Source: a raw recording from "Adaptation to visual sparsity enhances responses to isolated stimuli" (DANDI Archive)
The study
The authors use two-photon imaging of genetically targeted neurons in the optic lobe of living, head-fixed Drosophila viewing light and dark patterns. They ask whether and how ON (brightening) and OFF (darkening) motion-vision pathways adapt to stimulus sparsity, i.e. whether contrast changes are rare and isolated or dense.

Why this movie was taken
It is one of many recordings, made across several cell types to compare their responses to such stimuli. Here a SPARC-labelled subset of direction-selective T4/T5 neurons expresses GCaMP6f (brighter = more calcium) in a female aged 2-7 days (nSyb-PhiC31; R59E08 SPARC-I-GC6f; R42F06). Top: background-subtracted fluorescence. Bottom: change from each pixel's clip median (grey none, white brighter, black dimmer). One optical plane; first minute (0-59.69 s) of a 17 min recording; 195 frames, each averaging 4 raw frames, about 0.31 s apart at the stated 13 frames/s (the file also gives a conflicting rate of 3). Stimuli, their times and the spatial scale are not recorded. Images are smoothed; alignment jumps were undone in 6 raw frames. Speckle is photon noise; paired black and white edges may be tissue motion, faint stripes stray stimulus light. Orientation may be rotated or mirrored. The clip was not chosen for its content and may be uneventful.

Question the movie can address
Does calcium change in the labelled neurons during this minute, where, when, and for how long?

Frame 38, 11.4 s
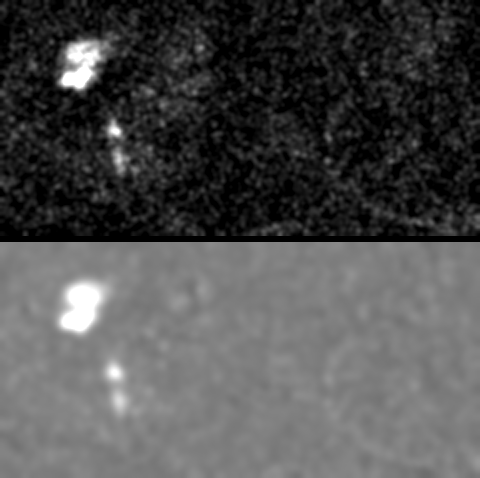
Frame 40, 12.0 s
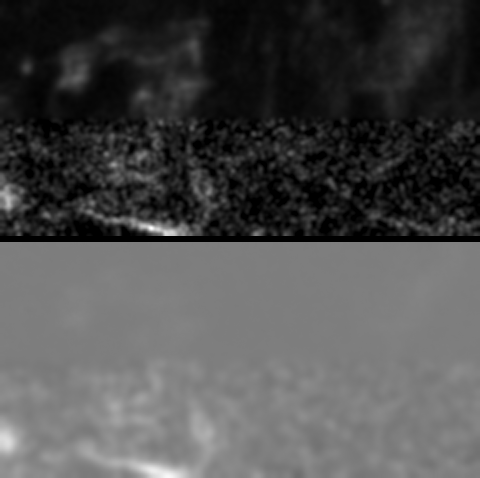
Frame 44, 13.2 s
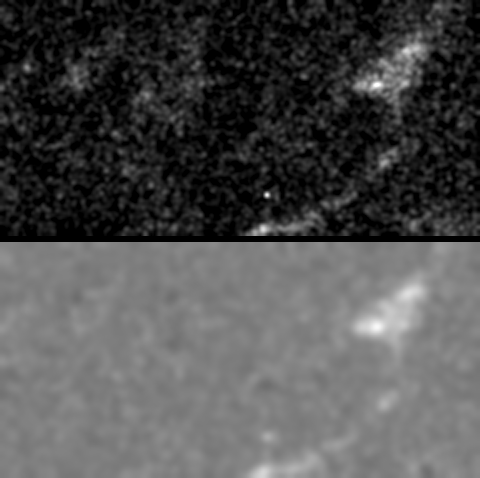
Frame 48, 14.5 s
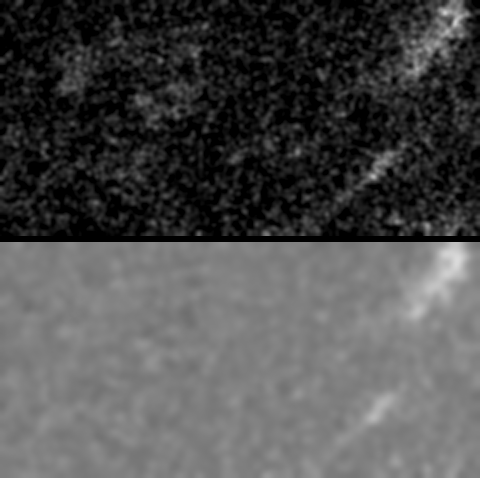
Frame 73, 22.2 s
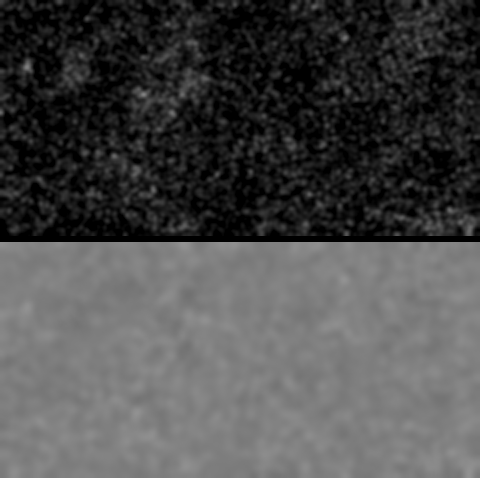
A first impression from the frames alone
Successive episodes cross the tissue in opposite orders: near-to-far twice, then far-to-near twice. Frames: the first episode runs from the L-shaped neurite and compact patch (9.2-11.4 s) through the marginal processes (12.0-12.6 s) to the far terminal (13.2-14.5 s). The second runs from the near-side arbor (23.7-24.0 s) to the mid-field neurite (24.6-24.9 s) and far strand (25.5 s). The third starts in the far terminal (32.6-33.8 s) and ends in the lobed arbor of the broader patch (35.1-35.4 s). The fourth starts on the far side (45.8-46.2 s), then takes the broader patch (47.4 s) and the compact patch (48.0 s). The notes report a reversal only inside the far terminal; here it extends across the field. Established: the optic lobe is retinotopic. Inference: wide stimuli swept visual space in opposite directions, so arbor positions would give a coarse visual map even without a stimulus log. Against it: the L-shaped neurite fires about midway through the third episode, earlier than a strict time reversal predicts, and only four sequences are available.

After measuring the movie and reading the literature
Fly motion neurons light up in opposing sweeps
In the two flies filmed from the start of the recording, calcium signals in sparsely labelled motion-detecting neurons crossed the imaged tissue one way twice and then the other way twice (clearly in 7 of 8 episodes), at nearly the same clock times, as expected if a moving pattern swept back and forth over a brain region laid out as a map of visual space.

The deciding test, comparing these sequences with a stimulus log, cannot be run: no log exists here, and the source paper could not be opened. What follows is order and timing in two flies.

T4 and T5 are the fly's local motion detectors and sit in a retinotopic lobe, where neighbouring places serve neighbouring points in space (established; PMC5582866; PMC12488493). A pattern crossing the fly's view should therefore light sparsely labelled arbors one after another, and in the opposite order when it returns.

The main movie fits. Its four complete episodes are separated by near-silence. The first two reach the near zone at 11.7 and 23.7 s and the far zone at 13.2 and 25.2 s; the next two start far, at 32.6 and 45.8 s, and peak near at 35.4 and 48.0 s. With one time per blob and untrimmed windows, rank correlations with position are +0.69, +0.80, -0.82 and -1.00 (joint p=0.0004). Single episodes are too sparse to stand alone. The brightenings have neurite shapes without dark partners, the delays exceed the 0.31 s averaging, and the one faulty frame was interpolated.

A second fly, rec_16123678, also filmed from its start, tests the pattern independently. Three of four episodes agree clearly; the third is weak or unordered (-0.18, 0.00), and the joint test still supports the pattern (p=0.0008 and 0.0004). Activity in the two flies matches best at zero to two frames of shift; none of 190 larger shifts reaches it. That argues against spontaneous waves. In the main fly a fifth episode begins as a copy of the first, 48.6 s later, although this lag did not stand out when background pixels were included.

I infer a fixed opening stimulus of four sweeps, two each way along the axis that projects on image x. Cause, axis, polarity and speed are untested. The first reader's idea needs correcting: this is not one sequence played backwards. The L-shaped neurite starts at 9.2, 33.5 and 57.8 s, at unchanged phase, and partly different structures answer different episodes. Episodes 1 and 3 share active structures in both flies (map r 0.38 and 0.79), episodes 2 and 4 only in the second (-0.05 and 0.60), so odd and even sweeps may differ in polarity or axis.

Topographic responses of T4/T5 terminals to moving patterns are already published (PMC5047565). What remains new is only a likely stimulus schedule for these recordings. The observation is real, but ordinary.

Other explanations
1) Four cardinal directions, odd sweeps on one axis and even on another, both projecting on x (refinement, about 30%). For: in the second fly episodes 1-3 and 2-4 share responding structures (map r 0.79, 0.60). Against: y slopes differ between flies.
2) Odd and even sweeps differ in light/dark polarity, each in both directions (refinement, about 40%). For: same pairing. Against: in the main fly only 1-3 pair (r 0.38; 2-4 r -0.05). The two refinements cannot be separated here.
3) Spontaneous travelling waves (about 3%). Against: same clock and order in another fly.
4) Chance order of few cells under full-field or static stimuli (about 8%). For: 3-10 blobs per episode, ep3 of the second fly unordered. Against: joint tests, p=0.0004-0.0036. A static stimulus list shown in a fixed spatial order would look like a sweep and is not excluded by the order alone.
5) Motion, splice, averaging or stray light (under 2%). Averaging 4 raw frames blurs time to 0.31 s, smaller than the 1.5-3 s delays. Against: neurite-shaped brightening without dark partners; only frame 40 is faulty. One optical plane hides parts of cells and cannot by itself create matched order in two flies.

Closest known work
Nearest: PMC5047565 (opened): two-photon calcium imaging of R42F06 T4/T5 terminals under gratings in several directions; topographic response maps; says their preference may conform to retinotopy. Same: cell class, method, mapped responses. Differs: dense labelling, gratings, no timing order across sparsely labelled arbors. Left as new: only the sweep order in these two recordings and the inferred schedule, not a principle.
PMC5582866 (opened): T4/T5 directional tuning; states that the optic lobe is columnar and retinotopic. Differs: apparent-motion light pulses within receptive fields (passages read).
PMC12488493 (opened): eye map linking columns to visual space; columnar neurons preserve retinotopy. Differs: anatomy and electrophysiology.
PMC13211874 (opened): moving bars in eight directions used to define T4/T5 tuning. Differs: no sweep order in the passages read.

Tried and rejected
A y component of sweep direction was unstable across fits and flies. Per-episode blob tests are underpowered; replaced by a joint test with untrimmed windows. Autocorrelation of overall activity gave no clean single period. The 48.6 s repeat lag failed with all pixels and came out best with sub-threshold pixels removed. Tm3 sweep directions were inconsistent. Episode 3 of the second fly stayed weakly ordered or unordered in most tests.

